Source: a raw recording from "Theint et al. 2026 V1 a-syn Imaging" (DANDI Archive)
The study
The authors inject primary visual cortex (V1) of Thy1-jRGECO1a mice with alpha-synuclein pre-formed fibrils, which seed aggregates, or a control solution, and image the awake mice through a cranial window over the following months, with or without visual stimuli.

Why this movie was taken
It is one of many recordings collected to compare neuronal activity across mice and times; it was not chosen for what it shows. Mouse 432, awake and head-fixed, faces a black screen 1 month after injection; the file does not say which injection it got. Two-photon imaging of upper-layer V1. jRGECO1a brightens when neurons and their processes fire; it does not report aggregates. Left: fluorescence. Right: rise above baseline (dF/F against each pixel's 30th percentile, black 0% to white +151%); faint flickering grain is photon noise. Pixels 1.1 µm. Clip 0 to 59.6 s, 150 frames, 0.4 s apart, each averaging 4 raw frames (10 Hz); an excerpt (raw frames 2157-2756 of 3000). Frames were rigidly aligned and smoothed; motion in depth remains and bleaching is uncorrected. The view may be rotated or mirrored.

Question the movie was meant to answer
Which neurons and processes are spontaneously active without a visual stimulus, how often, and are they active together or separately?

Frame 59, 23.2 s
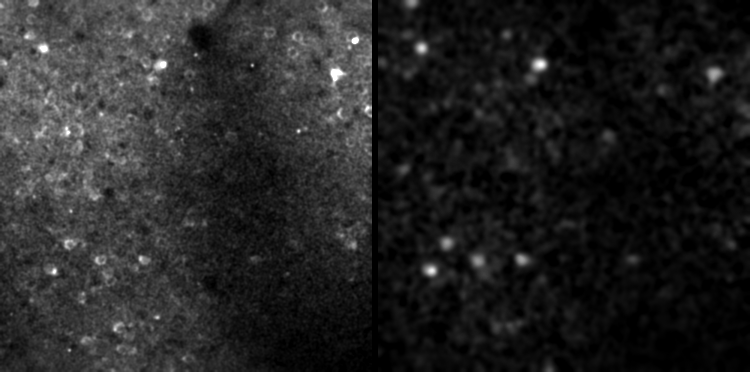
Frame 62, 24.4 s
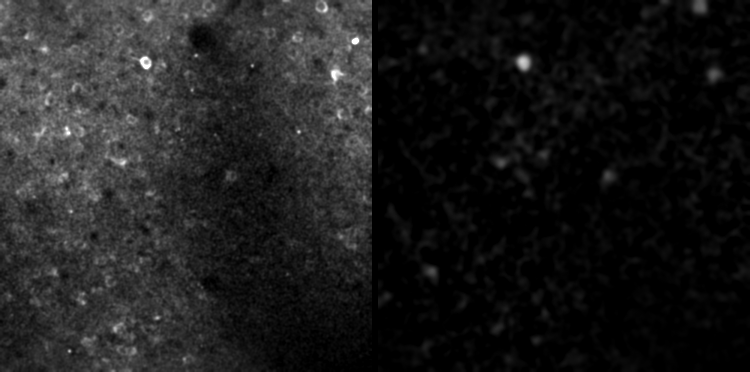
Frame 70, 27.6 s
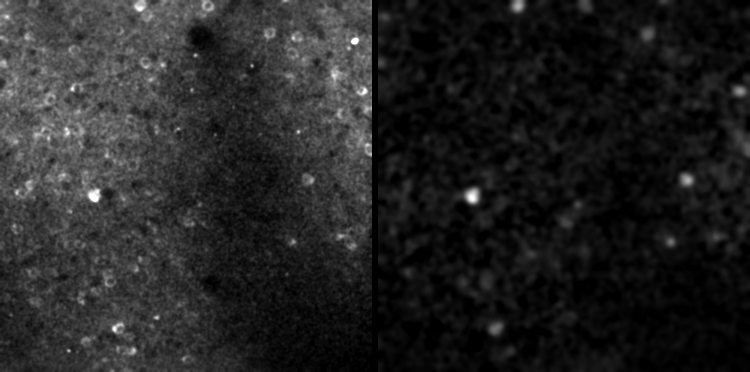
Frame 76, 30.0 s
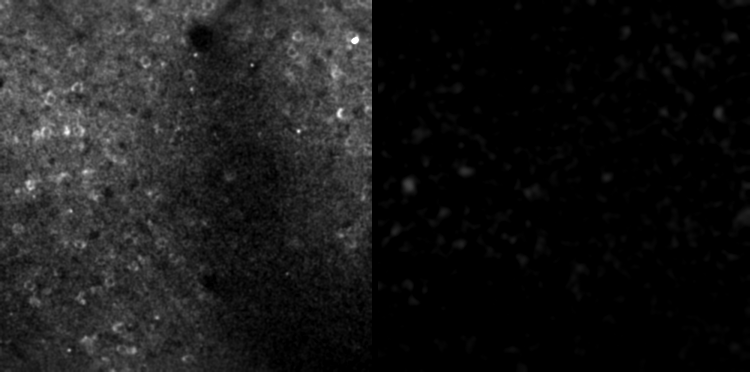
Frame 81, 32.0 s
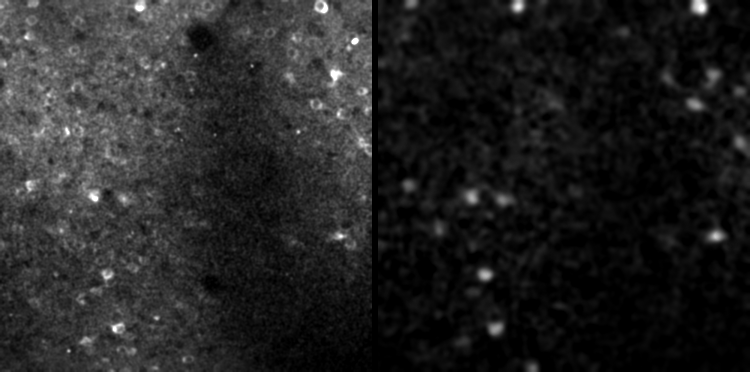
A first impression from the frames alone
Much the same set of neurons fires at 23.2 s and again at 42.4 s, so a recurring ensemble may exist after all. Seen: matching positions between the sampled dF/F frames, about five of the seven or so clear somata at 23.2 s stand out again at 42.4 s, 19 s later. They lie on both sides of the vessel shadow, and the recurring burster and its partner are absent both times. Inference: with about 100 active sites, and roughly 7 and 13 spots in the two frames, random draws from equally active cells would share about one. The notes concluded that there was no fixed ensemble, but partial reactivation of one subnetwork would fit better here. Other work has reported that spontaneous V1 activity can replay recurring groups. Unequal firing rates could inflate the overlap.

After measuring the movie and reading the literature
Same visual neurons fire together twice, 19 seconds apart
In one awake mouse facing a black screen, eight visual-cortex neurons (five by a stricter count) out of about 230 measured lit up together at 23.2 s and again at 42.4 s, more than chance predicts, but they never did so a third time in the minute, so this is one repeat and not a proven fixed group.

The first reader noticed that much the same neurons light up at 23.2 s and 42.4 s. That is correct. Five bright somata at frame 59 reappear at frame 107 at the same pixels, on both sides of the vessel shadow, while two clear members of the first event stay dark. The burster and its partner are silent both times. Of 232 measured ROIs, 17 and 12 are active and 8 are shared; by a stricter threshold 13, 11 and 5.

Does this make a recurring ensemble? The needed tests are a third return and behaviour. Behaviour is missing and only 60 of 300 s are here. Within that minute the third return did not come: outside the two moments the eight cells are no more correlated than equally active cells and never coincide more than three at a time. A further joint event of five of them, implanted at good brightness, would almost always have been detected. Onsets were almost simultaneous the first time and staggered over about a second the second time.

The overlap itself probably exceeds chance. Swapping events while keeping each cell's count, and even its slow rate changes, predicts 0.9 to 2.7 shared cells instead of 8. Corrected for having picked the pair, the probability is mostly 0.002 to 0.03, rising to 0.07 for some settings. Other measures are weaker: graded pattern correlation ranks fifth and does not beat shifted data, and onset-only counts do not single the pair out.

Motion in depth spoils the end of the clip, including the competing pair 134/139. Inactive tissue at frames 59 and 107 looks normal and no cell dims. Averaging blurs timing below 0.4 s but would not pick the same cells twice.

The method finds true recurrences: the grating movie gives 15 shared cells exactly eight trial periods apart. None of four other spontaneous movies has a comparable long-lag pair, although mouse 408 has a mild overall excess and small repeats would be missed there. A whisk or change in arousal could explain two partly overlapping events; neuropil was bright only at the first.

Recurring groups in spontaneous V1 activity are already reported, with long sessions and shuffles, in PMC8376248. The source preprint could not be opened. I judge the observation sound, excess overlap likely, the cause untested, and a fixed ensemble unsupported here. The whole 3000-frame session would decide it.

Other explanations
1) Chance after picking the best-looking pair. For: two events only; search-corrected p reaches 0.06-0.07 in some variants; graded correlation (p=0.36), onset-only counts and the 60% display threshold do not single the pair out. Against: p 0.002-0.03 in most variants. About 15-20%.
2) Unequal or slowly changing firing rates (the reader's own caveat). For: three shared cells are busy (15-19 active frames). Against: rate-preserving swaps give about 0.9, and block swaps down to 3.2 s at most 2.7, against 8. Excluded as the whole explanation.
3) Motion in depth. For: frames 136-145 are degraded; depth motion is uncorrected; image similarity with all tissue included is below median in both frames (ranks 23 and 36 of 150). Against: with ROIs masked it is 0.786 and 0.777 (median 0.784; 107 ranks 38), residual shift about 0.4 px, and no ROI dims below -3 SD. About 5%.
4) Arousal, whisking or running drives a state-responsive subset. For: neuropil is bright at 59 (rank 142 of 150). Against: ordinary at 107 (rank 87), and shared cells follow neuropil no more than others (0.15 against 0.13). Untestable without behaviour; about 40%, overlapping with the best explanation.
5) Neuropil bleed or split ROIs. Two members lie about 17 µm apart, but dropping one leaves 7 shared, p=0.004, and full neuropil subtraction keeps the pair on top.
6) Processing. Averaging 4 raw frames and thresholding could merge events up to 0.4 s apart into one 'joint' event, so synchrony finer than 0.4 s is not claimed; it applies equally to the shuffles and cannot pick the same cells twice. Rigid alignment and smoothing (1-2.8 px) cannot create matches 17-384 µm apart. The excerpt limits the number of events and could hide later returns.

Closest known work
Nearest, PMC8376248 (passages opened), Long-term stability of cortical ensembles: awake mouse V1 L2/3, spontaneous activity under a static blue screen, Jaccard similarity of frames, ensembles exceeding shuffles and recurring within 5-min sessions and over weeks. Same: groups of V1 neurons reappearing without a changing stimulus, shuffle-tested. Differs: GCaMP6, many recurrences, locomotion measured, frame similarity over 2/3; here jRGECO1a, one repeat in 60 s, 8 of 21 cells (Jaccard 0.38), no behaviour. Left as new: only this instance in this mouse, with no third return.
PMC8643497 (passages opened): striatal alpha-synuclein fibril seeding, awake S1, 9 months; pair correlations raised during whisking and not in stationary periods. Differs: area, route, indicator, average pairwise correlation instead of set recurrence; this mouse's injection is unknown.
PMC11015011 and PMC10346858 (abstracts only): V1 ensembles with visual stimulation or learning.
Miller et al. 2014 is cited in PMC8376248 for spontaneous ensembles; not opened (the id tried, from memory, failed).

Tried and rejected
Plain swap null on active frames: breaks up event durations and overcounts baseline overlaps, so replaced by event-level swaps. Circular shifts alone ignore the population rate. First ROI merge dropped the (162,62) soma; fixed. Pair 134/139 as a second ensemble: rejected, next to or inside degraded frames. Mouse 408 pairs 125/133 and 30/130: dropped by the motion filter; the filter also flags strongly active grating frames, so it is conservative and may remove real events. Frame 59 as a template: next best after 107-108, beyond its own neighbours, is about 0.2, so no third occurrence.

